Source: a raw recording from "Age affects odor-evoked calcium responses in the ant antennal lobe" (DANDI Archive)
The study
The authors image calcium in the antennal lobe of living clonal raider ants (Ooceraea biroi) given general odorants, alarm pheromones or paraffin oil solvent. They ask whether odour coding differs between ants about two weeks old (nurse-like) and about two months old (forager-like).

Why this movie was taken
It is one recording of many in that comparison, not chosen for what it shows, and may be uneventful. The ant is a 61-day-old clonal line B worker (ie1-DsRed, ObirOrco-QF2, 15xQUAS-GCaMP6s), given 3% 4-methyl-3-heptanol, an alarm pheromone; the odour was triggered from 2.4 to 7.4 s. Two-photon GCaMP6s reports calcium in Orco-positive olfactory sensory axons in the glomeruli. Right antennal lobe; up is lateral, right anterior. Top row: mean of 4 planes, 25-70 µm deep; bottom: mean of 4 planes, 85-130 µm. Left: fluorescence, contrast set per row. Right: dF/F against the first 3 volumes (dark grey none, brighter a rise, black a fall), smoothed. 40 volumes, 1.21 s apart, 0-47.18 s; 0.385 µm per pixel. Only 8 of 33 planes are used, so some glomeruli are missed. Planes are aligned in x and y only; depth shifts can cause mottling or flicker, and bleaching slow dimming.

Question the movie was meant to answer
Does calcium in the glomeruli change around the odour stimulus, and if so where, when and in which direction?

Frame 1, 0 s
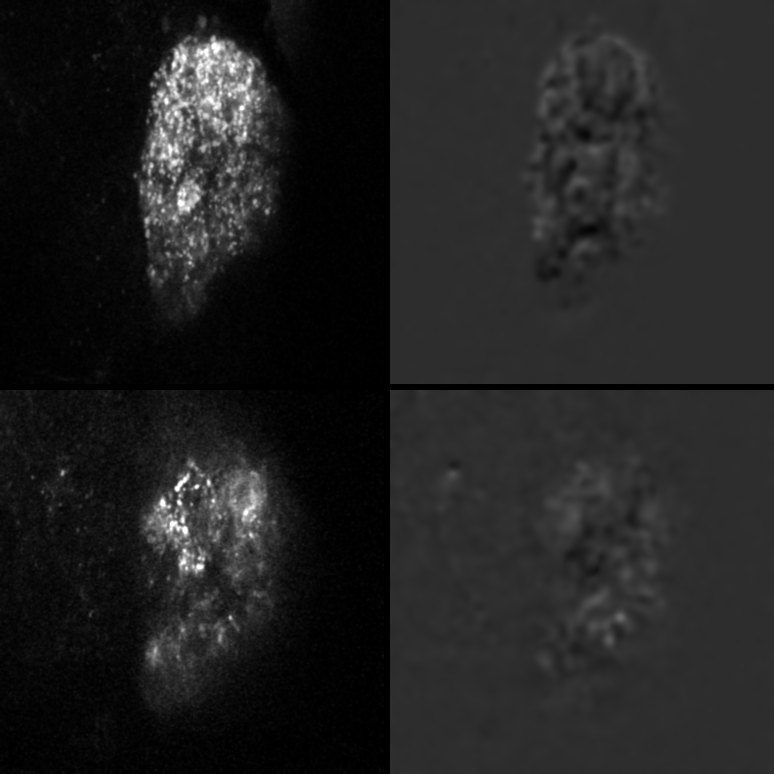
The antennal lobe is at rest here, about two seconds before the alarm pheromone, and its sensory axons show no organised calcium rise. Each olfactory sensory neuron in the antenna generally expresses one odorant receptor, which forms a cation channel with Orco. Odour binding depolarises the cell, spikes travel to the lobe, and calcium enters the axon terminals, where GCaMP6s reports it. Axons sharing a receptor converge on one glomerulus, so an odour's identity becomes a spatial pattern of active glomeruli. Clonal raider ants have roughly 500 of these, and earlier work in this species found that alarm pheromones activate only a few. The experiment asks which glomeruli 4-methyl-3-heptanol recruits in a forager-aged ant.

The shallow planes are densely packed with labelled terminals, including one compact, bright, probably single glomerulus on the medial side of mid-lobe. In the deeper planes, bright puncta partly surround a dimmer core, with fainter neuropil around them. These differences combine axon density, reporter level, resting calcium and depth, so brightness alone does not mean activity. The dF/F is close to zero with fine paired light and dark mottling, which fits small tissue shifts better than glomerulus-wide firing, although weak spontaneous activity cannot be excluded.

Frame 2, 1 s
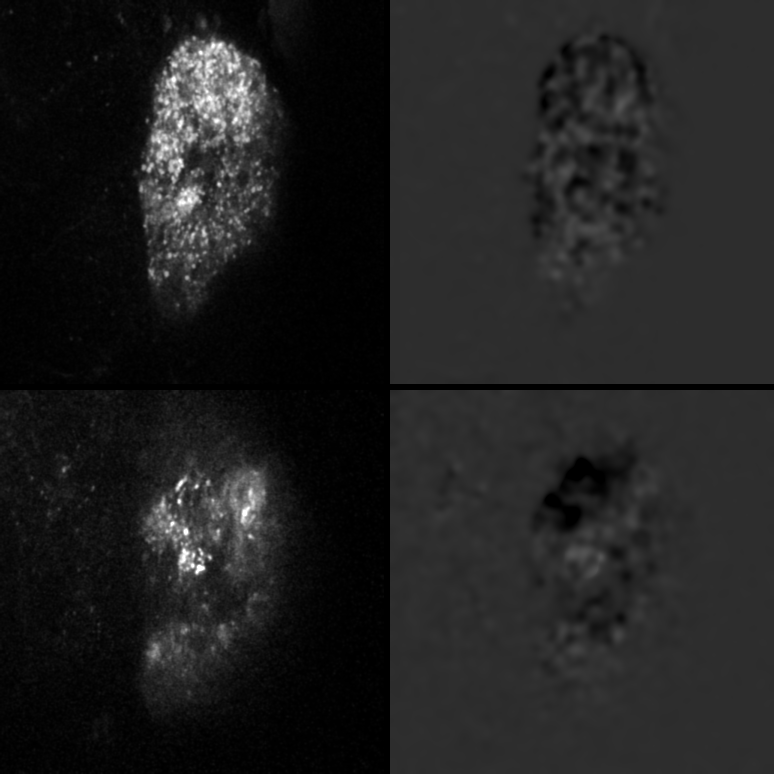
The antennal lobe is still unstimulated, with the alarm pheromone more than a second away, so this interval shows how unsteady its baseline is. In the deep planes, the lateral-posterior arc of bright puncta loses much of its signal, and a small cluster just medial to it brightens slightly. The puncta disappear or change shape rather than dimming together, while the shallow lobe darkens in patches along its lateral and posterior rim. This fits the brain moving in depth, perhaps with haemolymph pumping or muscle movement, and carrying terminals out of the imaged planes. Decay of a spontaneous calcium transient, or inhibition of resting activity, is possible but explains the altered texture less well. Because this volume is part of the dF/F baseline, later rises in that arc need caution.

The compact glomerulus noted earlier is better described as slightly posterior in mid-lobe, and it shows no clear response.

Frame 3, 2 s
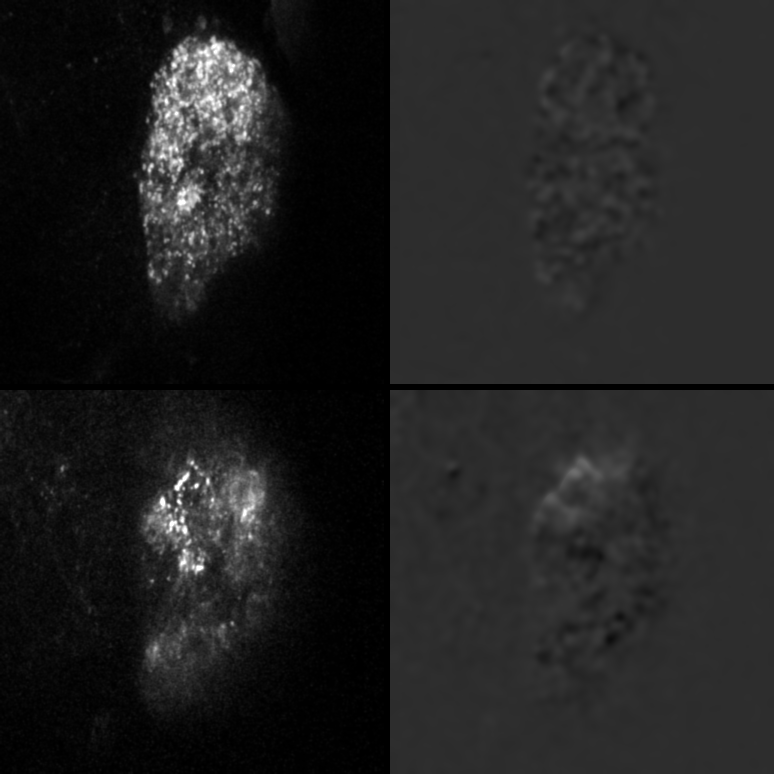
The sensory axons show no recognisable odour response as the alarm pheromone is triggered. This volume falls almost exactly at the trigger, and the odour must still reach the antenna, bind receptors and drive spikes into the lobe before calcium builds up in the terminals.

In the deep planes, the lateral-posterior arc recovers its puncta in a string around the dimmer core, while the small cluster medial to it falls back. These opposite reversals support the earlier reading that tissue moved in depth and has now largely returned. A very early calcium rise in the arc cannot be strictly excluded, but its slightly positive dF/F is expected, because the previous dip lowered the baseline average.

The shallow glomeruli show only fine mottling, and the compact mid-lobe glomerulus stays near baseline. Since this volume is also the last of the baseline, any response already starting here would make later rises look slightly smaller.

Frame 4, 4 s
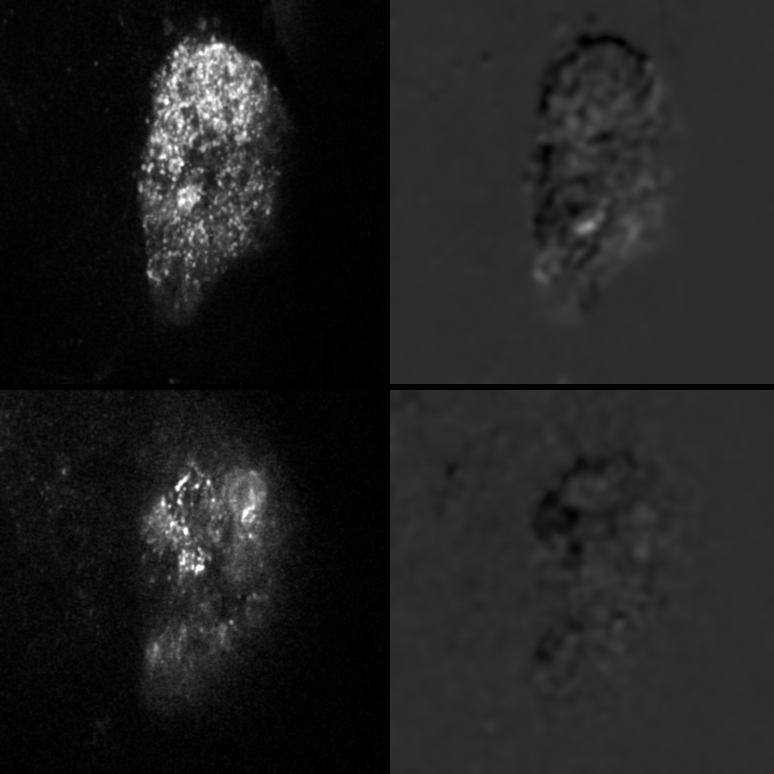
The first candidate odour response appears about 1.2 s after the trigger, late enough for alarm pheromone to have reached the antenna and for calcium to have begun building in sensory terminals. In the shallow planes, a small, elongated patch just medial to the compact mid-lobe glomerulus gives the strongest dF/F rise so far, while that glomerulus does not brighten. A local rise would fit activation of one glomerulus, or part of one, by axons sharing a receptor.

The lobe also moved, however. Its shallow lateral and posterior rim darkens while its anteromedial side brightens, as expected if tissue shifted or tilted, and dark flecks border the new patch. In the deep planes, the lateral-posterior arc dims again and the anterolateral neuropil shows a sharper outline, more consistent with a depth change than inhibition. The patch is therefore provisional: a calcium response should persist or grow during the odour and then decay, whereas movement should reverse with the rim.

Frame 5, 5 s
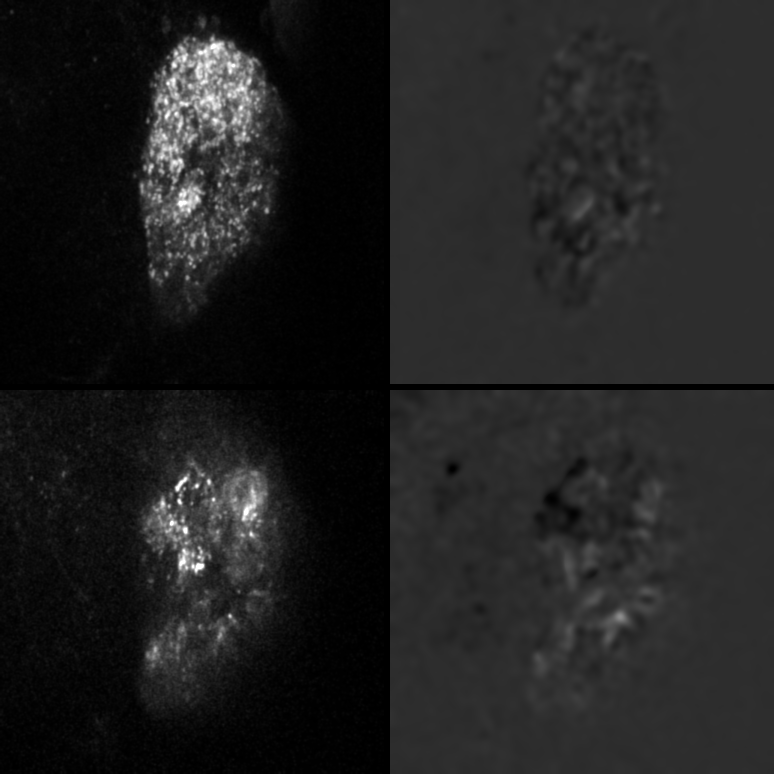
The alarm pheromone has been on for about 2.4 s, yet the shallow sensory axons show no strong, sustained calcium response. The patch medial to the compact mid-lobe glomerulus, about two-thirds above baseline one volume ago, is now slightly below it, just as the dark lateral and posterior rim has recovered. GCaMP6s needs longer than that to decay completely, so the patch was probably mostly movement, though a brief response on top is not excluded. The compact glomerulus itself has a weak dF/F rise, but only in a strip along its anteromedial edge. That edge is no brighter than it was at rest at 0 s, and the glomerulus as a whole is only about 3% above baseline, so a small shift of its outline explains this at least as well as calcium entry.

The deep terminals change more. Streaks of positive dF/F appear across the medial half of the lobe, strongest toward its anterior side, while the lateral-posterior arc stays dark. Recruitment of several deep glomeruli is possible, but the thin, branching streaks and opposing changes fit a depth shift or tilt at least as well. Persistence in the next volumes, while odour continues, would favour calcium.

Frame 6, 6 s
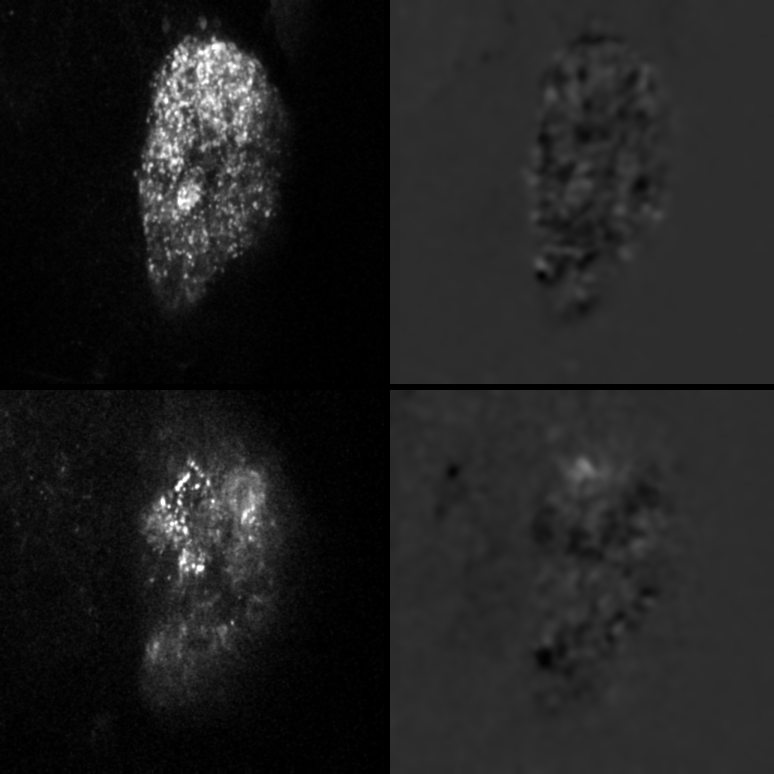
The alarm pheromone has now been on for about 3.6 s, and the deep medial axons have lost the streaks of positive dF/F they showed one volume earlier. Several of those sites now fall slightly below baseline. GCaMP6s can decay in about a second, but calcium driven by continuing odour would not be expected to vanish so completely, so tissue movement is now the better explanation. The lateral-posterior arc recovers much of its signal at the same time, as a returning depth shift would predict.

The lateral end of that arc recovers most, giving a soft-edged dF/F rise where its terminals form a string of puncta. Axons entering one glomerulus could be responding, but these terminals as a group are only about as bright as they were at 2 s, before odour could act, roughly 20% above the baseline average. The dip at 1 s lowered that average, so much of this rise is the tissue coming back to where it was. In the shallow lobe, the compact glomerulus's faint rise has moved from its anteromedial edge to its lateral side without growing, which fits a small shift better than calcium filling one glomerulus.

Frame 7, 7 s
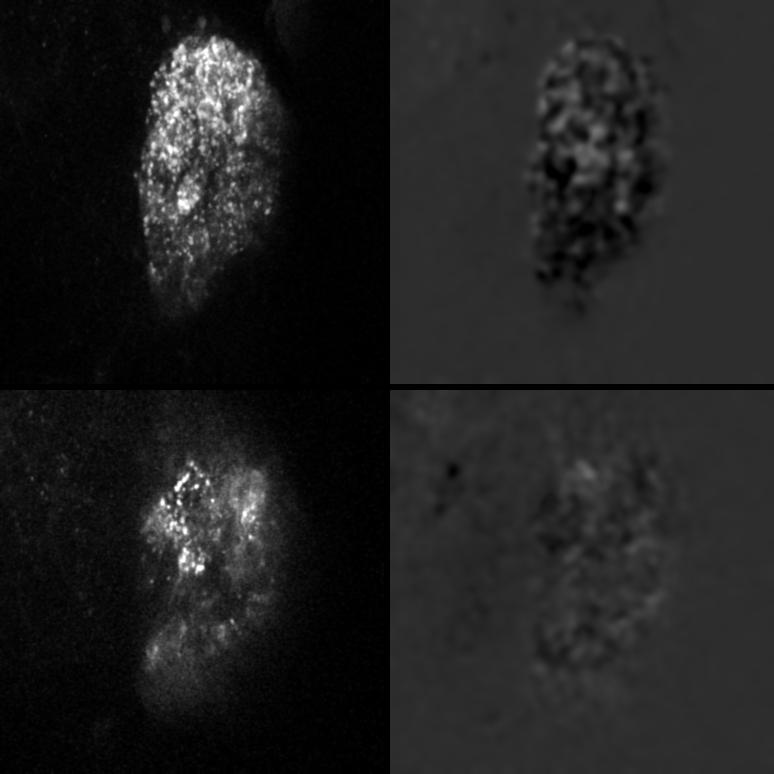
The shallow axons show a mixed change that looks more like tissue movement than an odour code, in the last volume before the alarm pheromone switches off. Terminals in the medial part of the lobe fall below baseline, while a mottled patch of positive dF/F appears in mid-lobe, just lateral to the compact glomerulus, with a deep dark spot against its posterior side. The puncta rearrange at the same time, as a shift or tilt in depth would cause. One glomerulus responding inside that patch remains possible. Presynaptic inhibition can shape insect sensory terminals, as in flies (PMC4994068), but it would not readily explain the altered texture.

The compact glomerulus dims to about 6% below baseline and loses its faint rise while odour is still on, which weakens it as a responder.

In the deep planes, the rise at the lateral end of the arc persists into a second volume, but at about half its size. Although it has outlasted the other changes seen during the odour, the same terminals were brighter at 2 s, before odour could act, so it is a weak candidate. The neighbouring anterolateral neuropil has also lost its ring-like outline, so movement is affecting these planes too.

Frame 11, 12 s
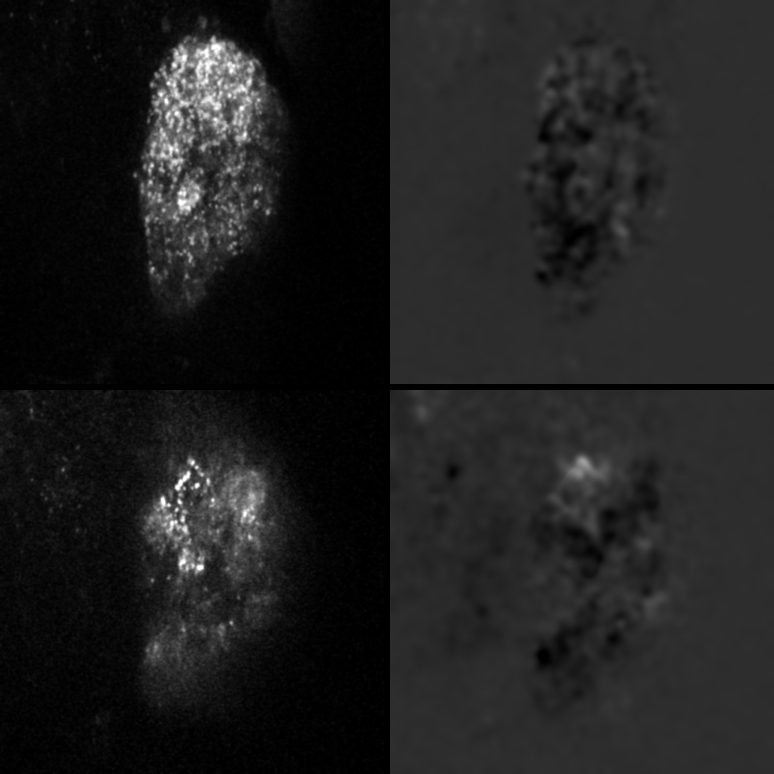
The deep terminals settle into a slowly changing pattern after the alarm pheromone switches off at 7.4 s, instead of showing an odour response that decays. The rise at the lateral end of the arc is present in every volume and is strongest now, almost 5 s after offset, at nearly 30% above baseline compared with 20% at 2 s, before odour could act. Continued firing from lingering odour could sustain calcium there. However, the rise follows the chevron of puncta rather than filling a rounded glomerulus, while the dimmer core's medial side and the anterolateral neuropil fall below baseline. This pairing, and growth after the odour ends, fit a slow depth drift or tilt better, although inhibition elsewhere cannot be excluded.

A smaller rise at the deep anteromedial edge lasts from about 8 to 11 s and then weakens. Its timing could suit a delayed response, but it is faint.

In the shallow axons, the mid-lobe patch disappears by 8 s, supporting movement, and the compact glomerulus shows no clear off-response.

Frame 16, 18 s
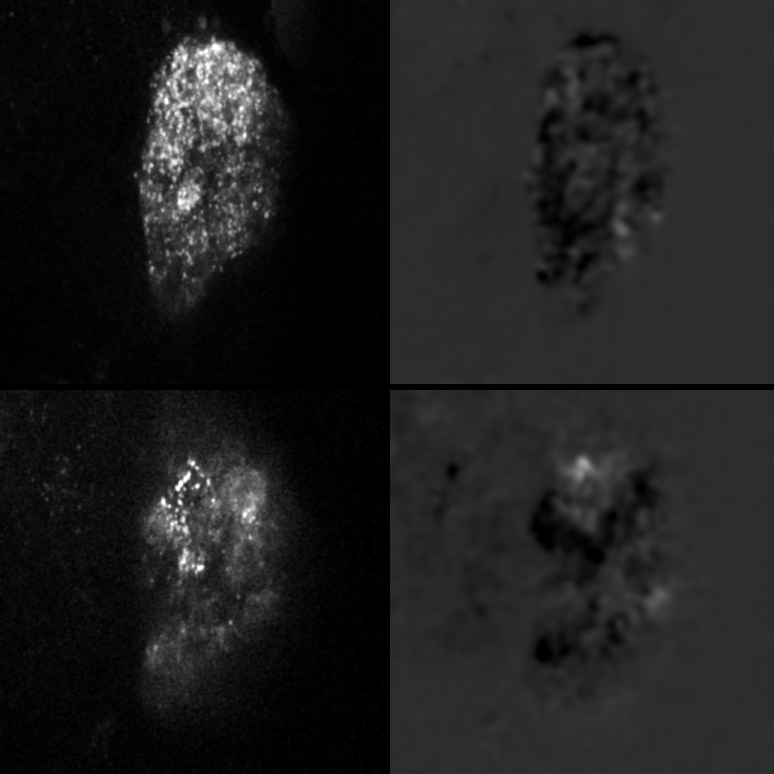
The deep sensory axons continue to fluctuate 5 to 11 s after the alarm pheromone ended, without a clear return to baseline. The rise at the lateral end of the arc is strong until about 13 s, nearly fades by 15 to 16 s, then rebuilds by 18 s. Decaying calcium would not rebound without renewed firing. The posterior part of the arc and the core's medial side fall below baseline from about 15 s and stay low, so lasting displacement with smaller depth shifts on top is the likelier cause, though spontaneous firing or inhibition remains possible.

The deep anteromedial rise, which the last note had weakening, instead regains strength and stays compact from 13 to 18 s. That steadiness and rounded shape would suit one glomerulus, but its late timing argues against a direct odour response.

In the shallow axons, a small anteromedial rise also persists beside terminals below baseline, probably through drift and some bleaching. The compact glomerulus stays near baseline.

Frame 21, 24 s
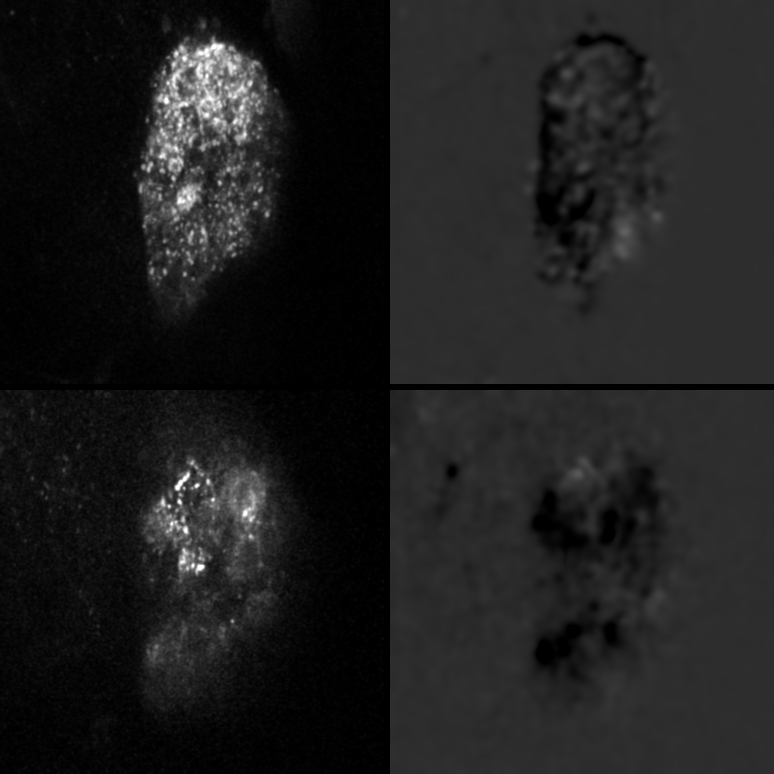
The deep sensory axons lose most of their two remaining dF/F rises 12 to 17 s after the alarm pheromone ended, but not as one calcium transient decaying. The lateral end of the arc weakens by 21 to 22 s, partly rebounds at 23 s and is faint by 24 s. The anteromedial rise loosens into branching streaks around 19 to 21 s, becomes compact again, then fades in that same last volume. This weakens the last note's suggestion of a single glomerulus there.

Their joint fading comes as the deep core and medial neuropil fall further below baseline, so a shared depth shift, probably with some bleaching, fits better than two glomeruli silenced separately. Late inhibition remains possible. The shallow lobe gains a thin dark border along its lateral and posterior edges while its anteromedial terminals stay slightly raised, again suggesting displacement. The compact glomerulus keeps its shape and shows no clear delayed response.

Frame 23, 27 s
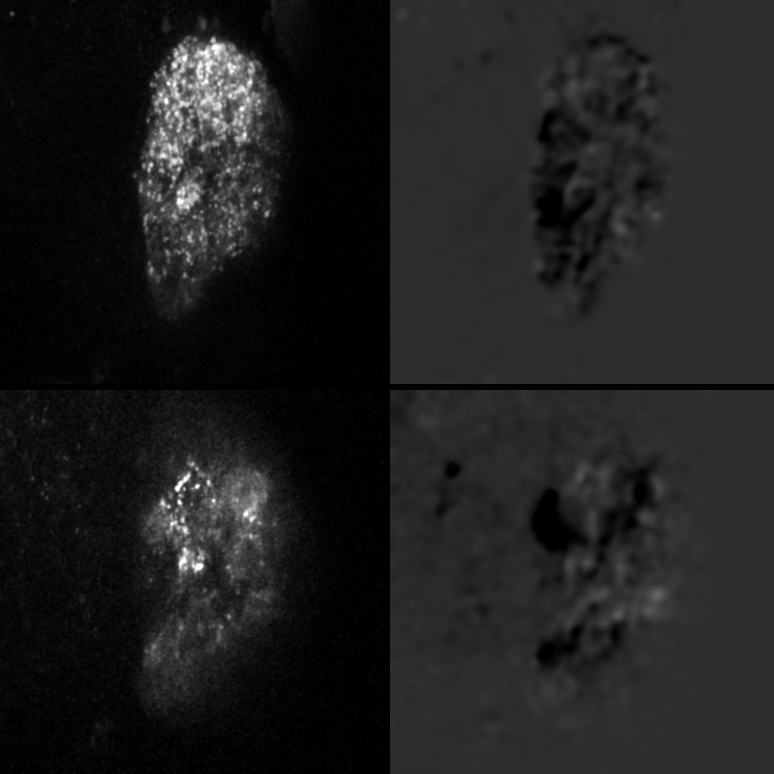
The deep sensory axons change again about 18 to 20 s after the alarm pheromone ended, far too late and too unevenly for a simple odour response. The lateral end of the arc rebounds at 25 s, then fades to weak streaks by 27 s, while the anteromedial rise returns and is stronger at 27 s. Their opposite course corrects the last note's impression that they fade together; tilting tissue could produce it, although separate spontaneous activity remains possible.

Thin positive streaks also spread through the middle and medial deep neuropil, and the broad anterolateral loss breaks into smaller spots. The posterior part of the arc stays well below baseline. Such fine rearrangement fits terminals moving through the imaged planes better than inhibition of whole glomeruli.

In the shallow lobe, the dark lateral border weakens as the anteromedial rise fades and posterior patches deepen, again suggesting displacement. The compact glomerulus looks slightly larger, but mixed dF/F around it argues against uniform calcium entry.

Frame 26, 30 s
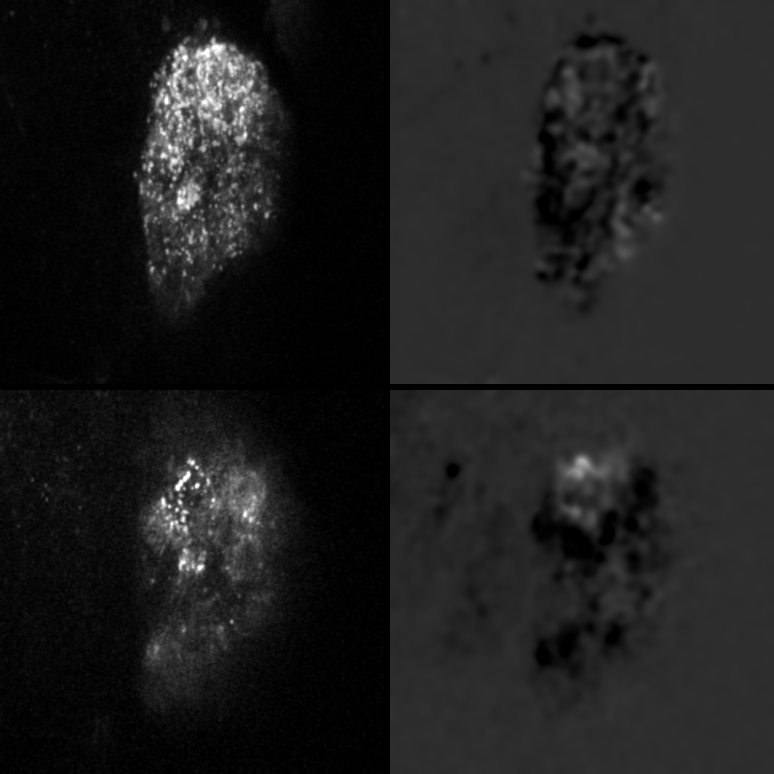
The deep sensory axons hold one pattern from 27 to 29 s, then rearrange within a single volume, nearly 23 s after the alarm pheromone ended. At 30 s the lateral end of the arc regains a dF/F rise of about 30%, the posterior part of the arc recovers some of its signal, and the loss moves toward the arc's medial part and the small cluster beside it. The anteromedial rise, which had weakened only slightly, disappears in the same step. Such opposite changes across the lobe fit an abrupt tilt or depth shift, perhaps from muscle activity or haemolymph pumping. Spontaneous firing at the lateral end remains possible, but it would not explain the losses elsewhere.

The shallow lobe moves on its own schedule. At 29 s its lateral and posterior rim darkens and its anteromedial side brightens, as at 4 s, and the patch site medial to the compact glomerulus rises again by about a third. That recurrence without odour strengthens movement as the explanation of the 4 s patch, although the earlier rise was twice as large. A mottled rise just lateral to the compact glomerulus is present at 28 s, gone at 29 s and back at 30 s, which likewise weakens the 7 s patch there as a response. The compact glomerulus itself shows no uniform calcium rise.

